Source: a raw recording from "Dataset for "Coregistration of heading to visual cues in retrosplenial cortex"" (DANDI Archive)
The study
The authors image calcium activity in posterior dysgranular retrosplenial cortex of awake head-fixed mice in a round, air-floated chamber with visual cues on its wall. They ask how this cortex aligns the sense of heading with visual landmarks, imaging local excitatory neurons or incoming axons.

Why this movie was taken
It is one of many recordings, not chosen for what it shows. Male mouse SKKS094 (Slc17a7-Cre) had a GCaMP6s virus injected in the anterodorsal thalamic nucleus; its axons are imaged by two-photon microscopy (920 nm). Stray labelled cell bodies or dendrites may show. Brightening reports calcium rises. A motor turns the chamber, wall and floor, around the mouse (first rotation block, lit according to protocol). Recorded heading starts at 295 degrees; full turns end at 18.9, 37.2 and 55.7 s. Cue positions were not recorded. Left: fluorescence, fixed contrast. Right: dF/F against each pixel's 25th percentile in the clip, lightly smoothed, dim pixels damped. It is a 59.6 s excerpt: 150 frames, 0.4 s apart, each averaging four raw frames (timed at 10 frames/s as in the paper; the file states about 20). Pixels are 1.09 µm, each panel about 390 µm wide (central crop). Sideways motion was corrected; focus shifts remain. The picture may be rotated or mirrored.

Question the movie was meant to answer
Does activity in these thalamic axons vary with heading relative to the chamber as it turns, and if so, how?

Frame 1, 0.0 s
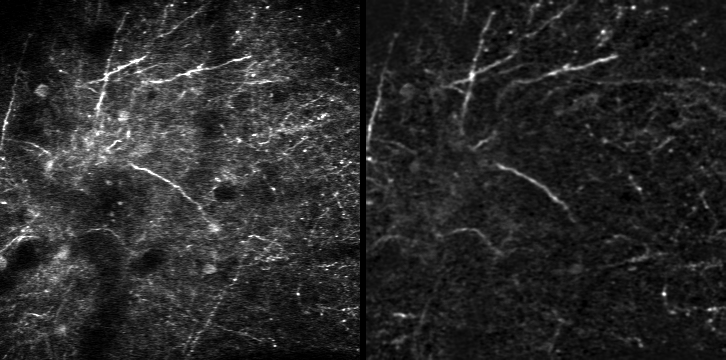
The anterodorsal thalamic nucleus sends axons into retrosplenial cortex, and here those axons fill with GCaMP6s, so spike-driven calcium entry brightens shafts and the presynaptic swellings (boutons) strung along them. In other work, many neurons of this nucleus are head-direction cells: each fires over a preferred range of headings, and the population acts as a compass that vestibular turning signals update and visual landmarks correct. Here the head is fixed and the chamber turns around it, so the vestibular organs should sense no rotation. Any heading tuning must rely mainly on the moving cues, the floor, or the animal's own movements.

At the starting heading of 295 degrees, a subset of the processes already sits above its own low-activity level. A thin beaded axon carries one intensely bright varicosity and a row of weaker ones, as expected for active boutons, while many neighbours visible in the fluorescence stay near baseline. Several long, smooth, thicker processes are also raised; these may be axon trunks or stray labelled dendrites, and a focus shift could lift them too. Sparse pale round bodies are probably stray labelled cells, and the dark gaps probably vessels. One heading cannot show tuning; the test is whether the same axons brighten again at this heading on later turns.

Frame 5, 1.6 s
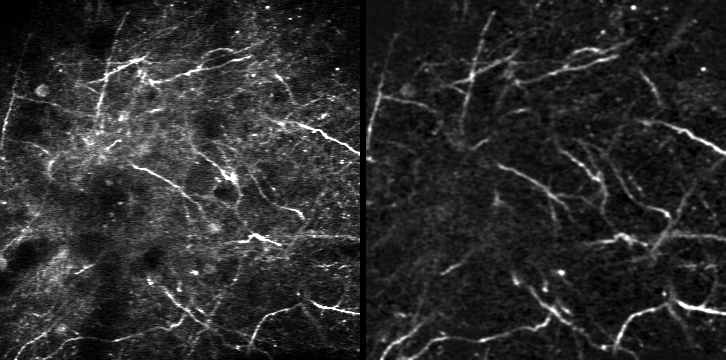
A set of neurites fills with calcium together here, most likely the branches of a few stray labelled neurons firing as the chamber starts to turn. Within 0.4 s, faint smooth, thick processes appear beside the small dark profile and along the field edge. They strengthen by 0.8 s, and others join at 1.2 and 1.6 s, including a thick low process, a short kinked segment and new branches extending from a process already visible. Meanwhile an arching process and a row of small boutons fade. The dark profiles, probably unlabelled cell bodies or vessels, the labelled cells and the static boutons keep their places; one profile looks redrawn only because bright branches now run round its rim. A change of depth should have altered those landmarks, so calcium entry explains the surge better, though a very small shift cannot be excluded.

The branching and thickness of these processes suggest stray labelled dendrites more than thin thalamic axons. The chamber has turned only about 30 degrees, a small heading change for such widespread recruitment, and movement or arousal at the start of rotation could have triggered it.

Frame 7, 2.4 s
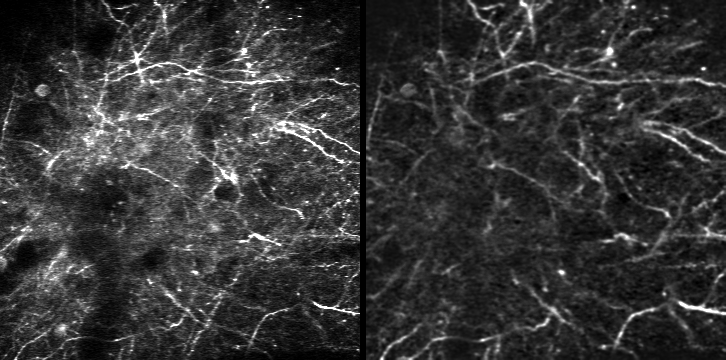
A second set of neurites takes up calcium while the first is still declining, so two populations overlap in time. At 2.0 s the old and new processes near the top of the field appear together. By 2.4 s a long trunk, a junction with an upward fork, a pair of thick fibres at the field edge and a small star-shaped junction are bright, while the steep process and the loops beside the small dark profile have fallen to about half to two-thirds of their peaks. That fall over about a second suits GCaMP6s, whose reported half-decay in virus-injected mouse cortex ranges from about 0.5 to 1.8 s [PMC4177405]. The labelled cells, dark profiles and static boutons keep their places, which argues against a change of depth.

The thick process at the edge stays near its peak, so the neurites differ in how long they stay active. The diffuse signal between them also peaks here, as expected if many thin, unresolved axons or branches are active too. The long trunk, running across most of the field with few branches, looks more axon-like than the first set; identity remains open.

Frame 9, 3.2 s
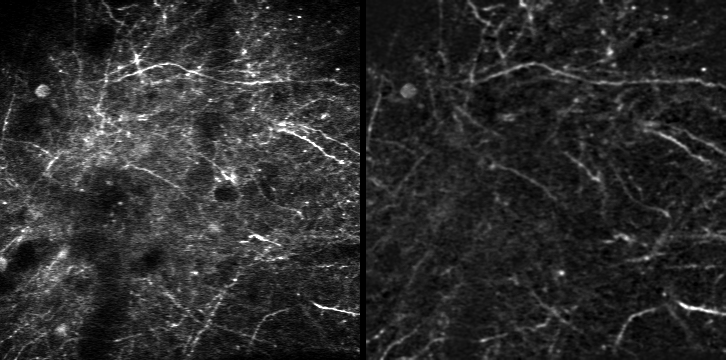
The labelled processes stay in place but lose signal together, most likely because calcium falls in all of them after a shared burst. Between 2.4 and 2.8 s the long trunk and the paired fibres change little; by 3.2 s both are dimmer along their visible lengths, as are the beaded fibres and several lower branches. A gradual decline over about a second suits GCaMP6s releasing calcium after spiking slows. The round labelled cell near the edge keeps its brightness, which argues against a general loss of light, and the thick process at the field edge stays strongly raised.

The round dark profiles, probably unlabelled cell bodies or vessels, look clearer as the bright branches around them fade, but they do not move. One of the paired fibres dims more than its neighbour, so the two may belong to different neurons. A shared fall could also reflect the mouse settling or changing arousal. The chamber has turned about 60 degrees, so heading tuning remains untested until these headings recur.

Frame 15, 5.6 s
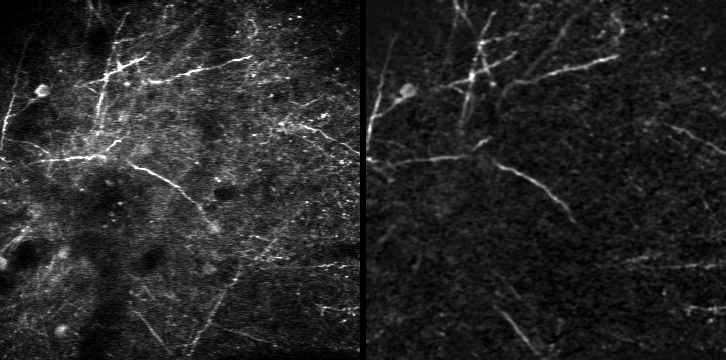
The active neurites sink close to their low baseline, then the set that was bright at the start fires again. From 3.2 to 4.8 s the long trunk, paired fibres and edge process fade gradually while the dark profiles hold steady, a pace that suits falling calcium.

At 5.2 s the crossing pair, the long upper process, the long oblique fibre and a fibre at the field edge brighten, and by 5.6 s they are sharp along the same paths as at 0.0 s, with a nearly horizontal process joining them. The round labelled cell near the edge brightens as well, and a process running from it towards the beaded edge fibre lights up with it, so calcium is probably rising in that cell and its neurite. This suggests that some of the labelled processes belong to stray local cells.

The chamber has turned about 105 degrees since the start, so this set has now been active at two quite different headings. That argues against a single narrow heading preference for these neurites, although no heading has yet repeated.

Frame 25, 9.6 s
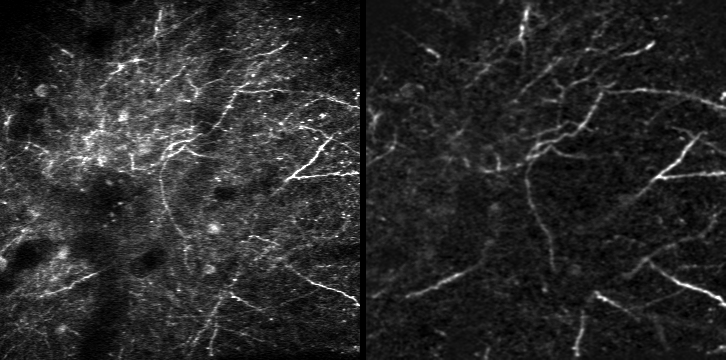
Calcium passes from one group of neurites to another here, in a tissue that keeps its place. The crossing fibres and the long oblique fibre from 5.6 s fade over about a second, while a kinked process with a bright varicosity appears by 6.4 s, lasts through 7.6 s and then weakens. The round labelled cell near the edge peaks around 6.0 s and then declines steadily, losing almost half its fluorescence by 9.6 s. It peaks with its attached process, as expected if the cell itself had a calcium rise.

By 8.4 s a forked upper process and several branches near it are raised, and by 9.6 s a branched arbor, a descending process, a long arching trunk and a sharp fork appear together. The dark profiles and static boutons do not change across these steps, so each group more likely lights through its own spiking than through a move to another layer; a slight tilt near the fading cell is still possible. The chamber has turned about 180 degrees, with no heading repeated.

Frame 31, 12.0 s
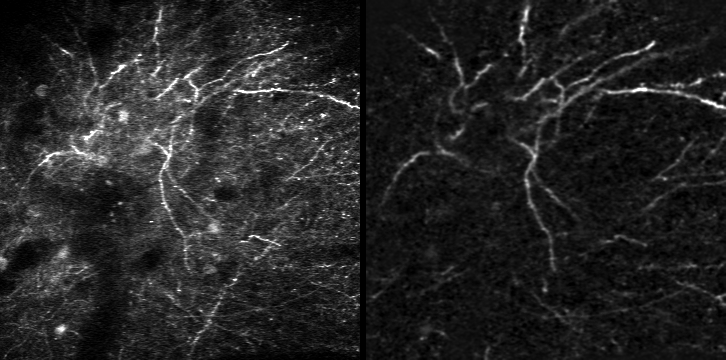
Several overlapping neurites most likely rise and fall on separate schedules here, rather than one arbor sliding out of focus. The slanting segment linking the central branch point to the long arching trunk fades from 10.8 s and is almost gone by 12.0 s, while both its ends stay bright. Spiking would not be expected to silence only the middle of one neurite, so the segment is probably a separate fibre crossing the others. From 10.8 s other branches emerge at the same branch point, and an arching process appears beside the large dark region. The fork seen at 9.6 s fades to half in about 1.2 s, slow enough for calcium decay. A neighbouring fibre appears below it as it goes.

From 11.6 to 12.0 s the branch point, its descending process and the trunk brighten together in nearly the same shape, a renewed calcium rise. The dark profiles and static boutons hold throughout. Several branches converging on one point suggest stray dendrites more than beaded thalamic axons. The chamber has turned about 230 degrees, with no heading repeated yet.

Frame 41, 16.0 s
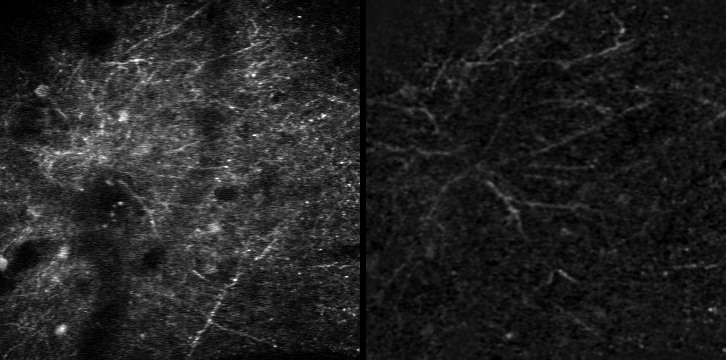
Calcium falling inside one branched arbor best explains the first half of this interval. From 12.0 to 14.0 s the central branch point, its descending process and the upper branches dim together in the same places, and by 14.8 s only fragments remain. A shape-preserving fade over two to three seconds suits GCaMP6s after a burst of spiking. The main dark profiles, round labelled cells and oblique beaded fibre meanwhile stay largely in place.

Near 13.6 to 14.4 s a small star-shaped junction at the field edge flashes; it also flashed around 2.4 s, roughly 140 degrees of heading away. Between 14.0 and 14.8 s a forked process lights along the upper field, then dims in place by 16.0 s, a fast rise and slow fall that again resembles a calcium transient. The same process was raised at 8.4 s, about 120 degrees away. Such branching suggests stray dendrites, and neither pair of flashes suggests a single preferred heading. The chamber has turned about 305 degrees, so no heading has recurred and tuning remains untested.

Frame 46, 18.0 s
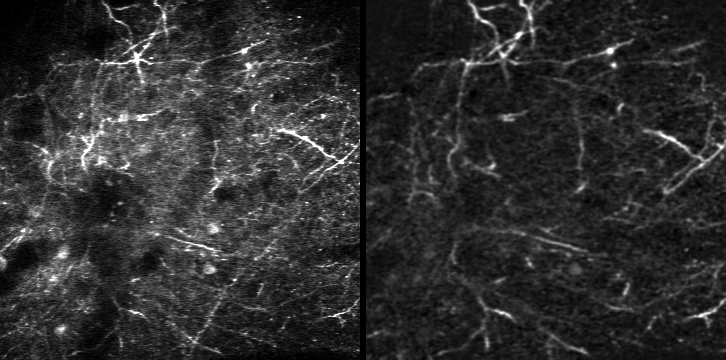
Many branches of what are probably stray labelled dendrites fill with calcium almost together at the end of this interval, after nearly two seconds of quiet. Until 17.6 s the old arbor sinks toward baseline. The plane probably drifts slightly as well, since the upper labelled cell fades while another, lower down, sharpens.

Then, within 0.4 s, a star-shaped junction with an upward fork, forked processes at the field edge and several lower branches become intense. Some, including the long upper process and a short segment beside a dark profile, were already faintly visible. The lower round cells, main dark profiles and oblique beaded axon stay in place, so a burst of spiking or dendritic calcium entry, in one large arbor or several cells, explains this better than refocusing alone. The star-shaped junction is the one that lit at 2.4 s, about 60 degrees of heading away, which also suits the same neurite firing again.

The beaded axon does not join in, so this is weak evidence about thalamic input. The chamber is about 15 degrees short of its first full turn, so the starting heading is about to recur.

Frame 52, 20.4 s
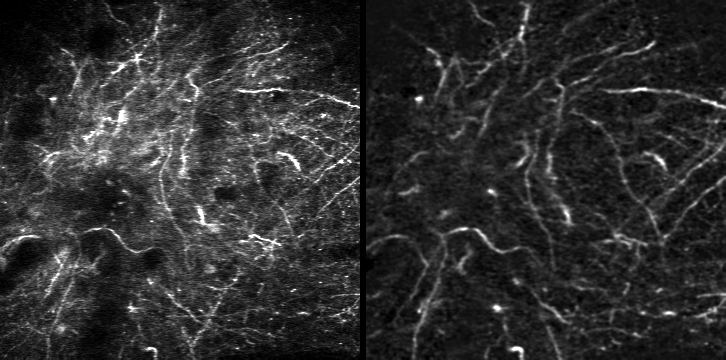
The arbor that lit at 18.0 s loses calcium, then a large new group of neurites fires. Until 20.0 s the star-shaped junction and most branches sink over one to two seconds, as expected when GCaMP6s reports falling calcium. The junction's horizontal branches vanish first while a descending one appears, so several neurites with different time courses probably meet there.

At 20.0 s a few short segments appear; by 20.4 s they lie among long fibres spread across the field, including an arching process beside the large dark region. The main dark profiles and the oblique beaded axon stay put. The long upper trunk and a descending branch repeat paths that were bright around 10 to 14 s, as expected if known neurites are firing again in the same tissue. Some lower cells do fade, so a slight shift may add to this.

The starting heading returned at about 18.9 s amid general decline, without a fresh surge. At 20.4 s the heading equals that of 1.6 s, and the thick low process and the short kinked segment are bright again as they were then. That is the first repeat at one heading, though most of the other neurites differ and movement or arousal could also recur.

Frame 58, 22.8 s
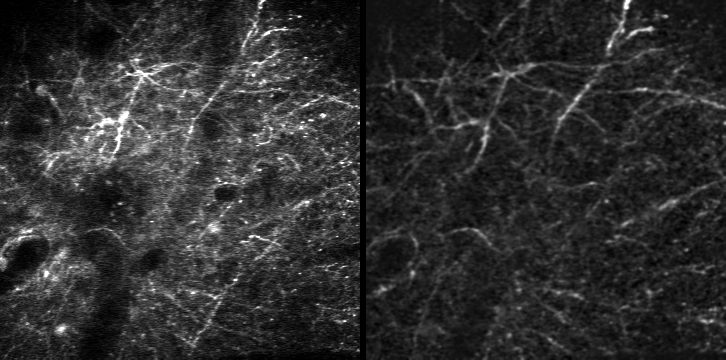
Falling calcium probably empties most of the fibre set that appeared at 20.4 s, while a few other neurites become active. Most fibres hold or strengthen until 20.8 s, then fade in place by 22.0 s, a pace that fits GCaMP6s decay. The upper trunk and the arching process outlast their neighbours, so they probably fired longer or belong to other cells. The lower round cells sharpen over the same period, so a slight refocusing may contribute, although the main dark profiles keep their places.

At 22.4 s a steep beaded fibre brightens along its length while nearby dark profiles hold, which suits a calcium transient. By 22.8 s a star-shaped junction and its descending branch join it, and bright processes now rim a large dark profile at the edge.

This is not the junction that lit at 18.0 s: it lies about 20 µm further into the field and its branches run differently. Its appearance therefore says nothing about whether that earlier junction prefers a heading. My notes record no such junction at the matching point near 4 s, so it does not repeat the first turn either.

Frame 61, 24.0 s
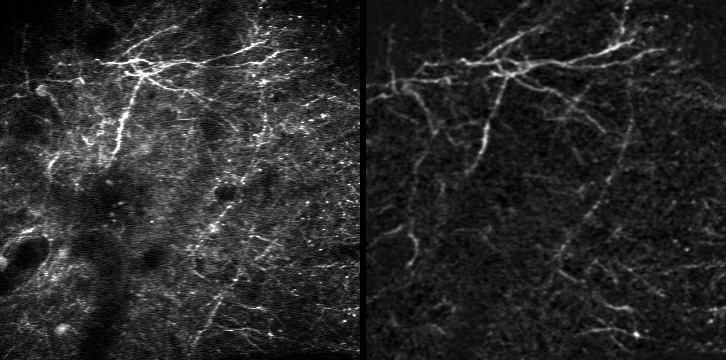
The neurites meeting at the star-shaped junction, probably stray labelled dendrites, most likely take up calcium together. By 23.2 s the junction and the upper and side branches running from or across it are much brighter and traceable further; they stay strong at 23.6 s and dim slightly in place by 24.0 s. The main dark profiles hold, which favours a calcium transient. The steep beaded fibre falls to about half between 22.8 and 23.6 s, as GCaMP6s can do, and the arching process fades too. The small star-shaped junction at the field edge flashes again at 23.2 s.

A separate long beaded fibre, more like a thalamic axon, gradually strengthens through 24.0 s.

These headings correspond to about 5.0 to 5.7 s of the first turn, when the crossing pair and the long oblique fibre were bright. Those fibres are dark now and a different group is active, so this return to the same heading brings no repeat.

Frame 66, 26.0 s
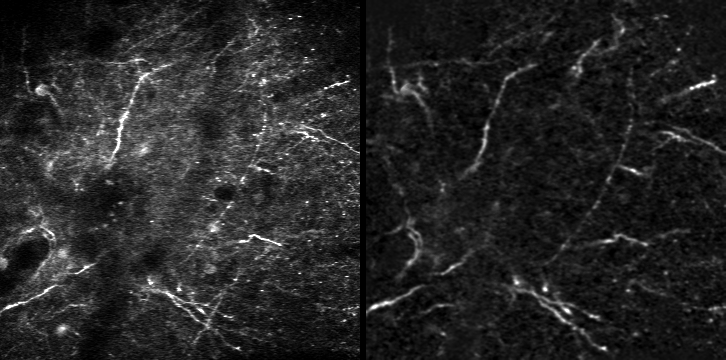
The star-shaped junction most likely breaks up because it was several overlapping neurites whose calcium falls at different times. Its oblique side branch is nearly gone by 24.8 s and its horizontal branches by 26.0 s, yet the descending process stays bright and ends in a short bend. Calcium falling across one arbor should dim that process too. The forked upper process lit without the descending one at 14.8 s, which also shows that the two need not fire together. The labelled cells and dark profiles barely change, so a depth shift is the weaker explanation.

Short segments meanwhile strengthen from 24.8 s, and a forked bundle low in the field becomes intense by 26.0 s. This bundle follows the thick low process seen at 1.6 and 20.4 s, but the heading is now about 110 degrees away, which argues against a single preferred heading there.

The long beaded axon stays modestly raised while the chamber turns about 40 degrees. That could be broad heading tuning, untuned activity or slightly better focus.

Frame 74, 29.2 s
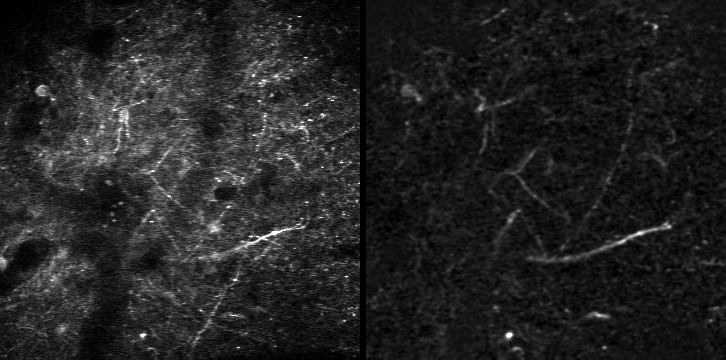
Two groups of neurites take up calcium in turn here, with a shared decline between them. By 27.2 s, short neurite segments and bright dots join the fading forked bundle. Their truncated ends suit neurites crossing the thin imaged plane at a slant, and many of them are the same pieces that lit at 20.4 s, now about 135 degrees of heading away. From 27.6 to 28.8 s most of these segments sink together in place while the labelled cells and main dark profiles hold, which suits GCaMP6s decay.

Within 0.4 s, a fork, a slanting segment and a long, nearly horizontal process then appear, with a bright spot low in the field. The long process and the spot were also raised, the process only faintly, near 14 s, roughly 60 degrees of heading away. They are not the arbor of 9.6 to 12.0 s, whose long trunk ran much nearer the top of the field. This is therefore no repeat at a matching heading.

The long beaded axon stays modestly raised through about 60 degrees more, roughly 100 since 24.0 s, which argues against sharp heading tuning there.

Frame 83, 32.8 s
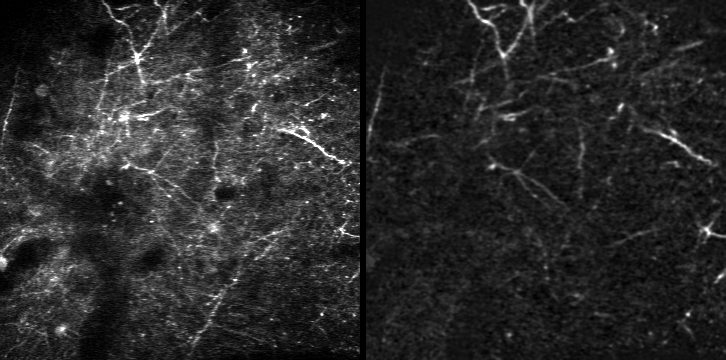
Calcium falls in one set of neurites while others that fired earlier become active again. The long, nearly horizontal process peaks around 29.6 to 30.4 s, is weaker by 31.2 s and is almost gone by 32.8 s, a pace that suits GCaMP6s decay. The upper labelled cell fades as the lower one becomes clearer, so slight drift may contribute, but the main dark profiles hold. At 32.0 s the crossing pair, edge fibre and oblique fibre of 0.0 and 5.6 s begin to return. By 32.8 s the star-shaped junction with the upward fork, a thick branched process and the small junction at the field edge have joined them.

The forked junction was last bright at 18.0 s, about 70 degrees of heading away, and the crossing set at headings further off, so neither repeats at a fixed heading. The small edge junction does better: it flashed at 13.6 to 14.4 s, within about 15 degrees of the present heading. It also flashed at 2.4 and 23.2 s, far from it, so the case is weak.

The long beaded axon breaks into a few faint spots over about 70 degrees, through lower activity or lost focus.

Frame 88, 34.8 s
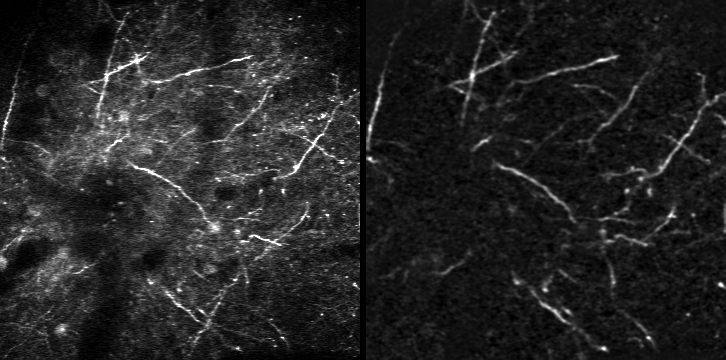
Separate neurites probably take up calcium one after another here, each lighting in place and then fading. The star-shaped junction and the thick branched process dim from 33.2 s while a hooked fibre crossing that process appears at 33.6 s, peaks around 34.0 to 34.4 s and then weakens. The labelled cells and main dark profiles hold throughout, and new fibres largely add to old ones rather than replacing them. The process meeting the lower central labelled cell rises, dips at 34.0 s and brightens again along the same path, which suits repeated spiking.

By 34.8 s the crossing pair, long upper process, oblique fibre and edge fibre of 0.0 and 5.6 s are all bright again in the same shape, and the thick low process and kinked segment join within 0.4 s. Winding segments with small swellings also appear; some resemble axon pieces, but their origin is uncertain.

The chamber turns about 40 degrees. The crossing set has now been strong at recorded headings of about 295, 40 and 250 degrees. I noted mostly fading near this heading in the first turn, so a narrow heading preference is unlikely for it, while a broad one remains possible.

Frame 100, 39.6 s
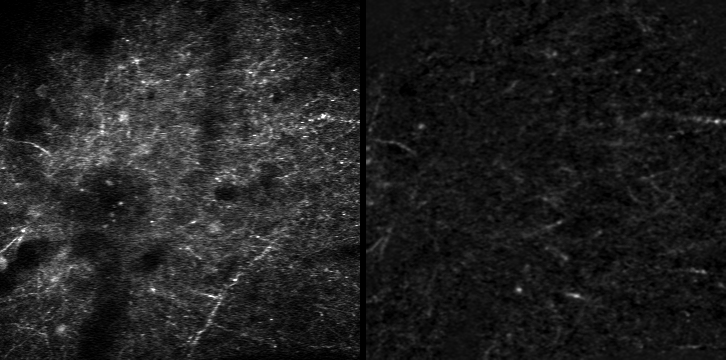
Calcium probably rises in a large branched arbor as the chamber completes its second turn, then falls across nearly all the raised neurites. Near 36.4 s a fork and a paired fibre at the field edge add to processes already bright. By 37.2 s a fan of branches spreads from one thick stem below the lower central labelled cell, a shape that suits a stray dendrite more than a thin thalamic axon. The fan and the upper crossing processes fade in place by 38.8 s, and little stays raised at 39.6 s. That pace suits GCaMP6s decay. The labelled cells, main dark profiles and oblique beaded axon persist, though faint new fibres at 38.8 s suggest slight drift.

One axon-like fibre goes the other way: a beaded process at the field edge brightens from about 39.2 s. A fibre there was briefly raised near 20.8 s too, at almost the same heading, but not near 2.4 s in the first turn.

I noted no such fan near 18.9 s, so this arbor shows no clear repeat at the starting heading. The thick low process and kinked segment, bright at 1.6 and 20.4 s, stay dark when their heading returns at about 38.7 s, having peaked some 3 s earlier. That weakens a fixed heading preference.

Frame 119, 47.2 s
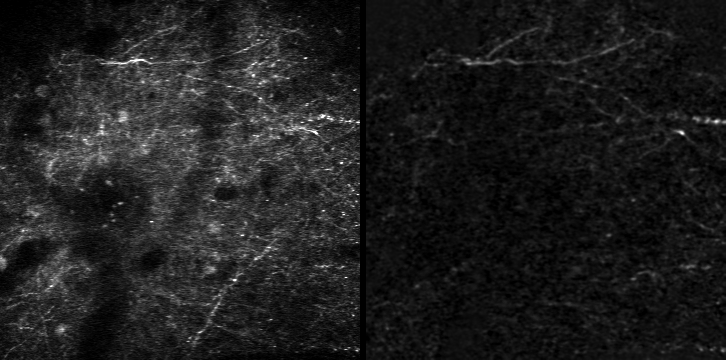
Calcium probably surges through a set of thick, branching neurites and then clears. The field is nearly quiet at 40.8 s; by 42.0 s two thick segments low in the field and a winding process beside a dark profile are intense. By 43.2 s they gain side branches and finer fibres join higher up. Most of the low set is dimmer along the same paths at 44.8 s and nearly gone by 46.0 s, a fall that suits GCaMP6s after spiking. Their thickness suggests stray dendrites. The dark profiles and labelled cells largely persist, but the oblique beaded axon weakens during the surge and then recovers, so slight refocusing probably contributes.

Upper fibres emerge by 46.0 s, and a long, nearly horizontal forked process dominates by 47.2 s. It is the process that lit at 8.4, 14.8 and 23.6 s, at headings spread over most of a turn, so it has no single preferred heading. One of the thick low segments and the winding process were also bright near 26 s, about 30 to 40 degrees of heading away, but not at the matching point near 6 to 7 s. A beaded, more axon-like fibre at the field edge disappears by 42.0 s and returns by 47.2 s, through activity or focus.

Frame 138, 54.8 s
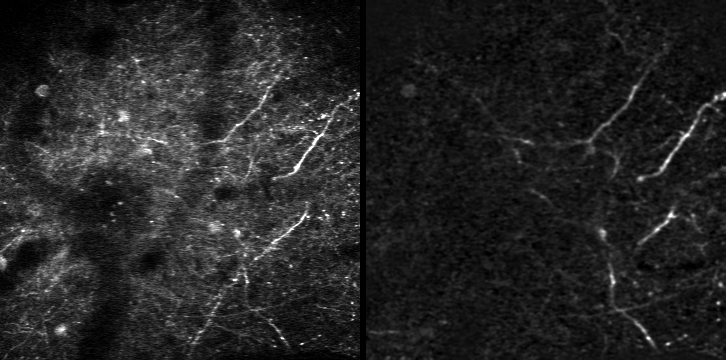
Branched neurites probably fill with calcium twice, separated by a near-silent gap. The long upper process fades by 48.4 s; at 49.6 s arching, forked and looping neurites appear faintly. By 51.2 s the loops, processes low in the field and a junction at its edge are intense along paths already traced. They dim in place by 52.4 s and almost vanish by 53.6 s, a fall that suits GCaMP6s decay. The oblique beaded axon weakens until 52.4 s, beside a broad blurred band, and then recovers. Slight depth shift therefore probably contributes, though reduced axonal activity is possible.

The loops and low processes are those of 0.8 to 1.6 s, now about 125 degrees of heading away. The central forked neurites were bright around 30 s, only some 20 degrees away, but also at 35.6 s. The small edge junction flashes near this heading for a third turn, after 13.6 to 14.4 and 32.8 s, though it also flashed twice at distant headings.

At 54.8 s a branched central process, two thick oblique segments and a descending one light up. They repeat the set of 34.0 s, about 45 degrees of heading earlier in its turn. This is about 17 degrees short of the third full turn.

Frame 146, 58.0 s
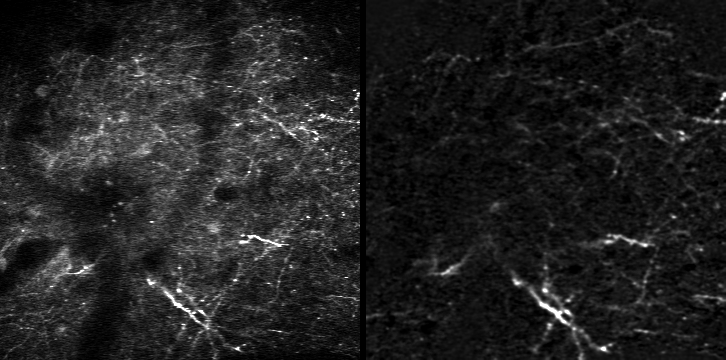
Calcium probably rises in a thick low process and a short kinked segment as the third turn finishes, while the imaged plane shifts slightly. Until 55.2 s the earlier branches only dim; by 56.0 s the kinked segment, a short steep process and the low process join them, and the old oblique segments fade by 57.6 s. The low process brightens along one path until 56.8 s and stays bright to 58.0 s, as sustained calcium entry could do. Its thickness and side branches suggest a stray dendrite. The upper, central and lower labelled cells all fade from about 56.4 s while nearby dark profiles persist, which suits a small depth shift; it cannot explain one process brightening in place.

The low process and the kinked segment were bright at 1.6 and 20.4 s, within about 20 degrees of the present heading. They were also bright at 34.8 to 36.4 s, some 65 degrees or more short of it, and near 26 to 27 s, over 100 degrees away. They therefore favour this part of the turn loosely at best. The beaded, axon-like fibre at the field edge also brightens from about 56.8 s, as it did near this heading at 20.8 and 39.2 to 41.2 s.

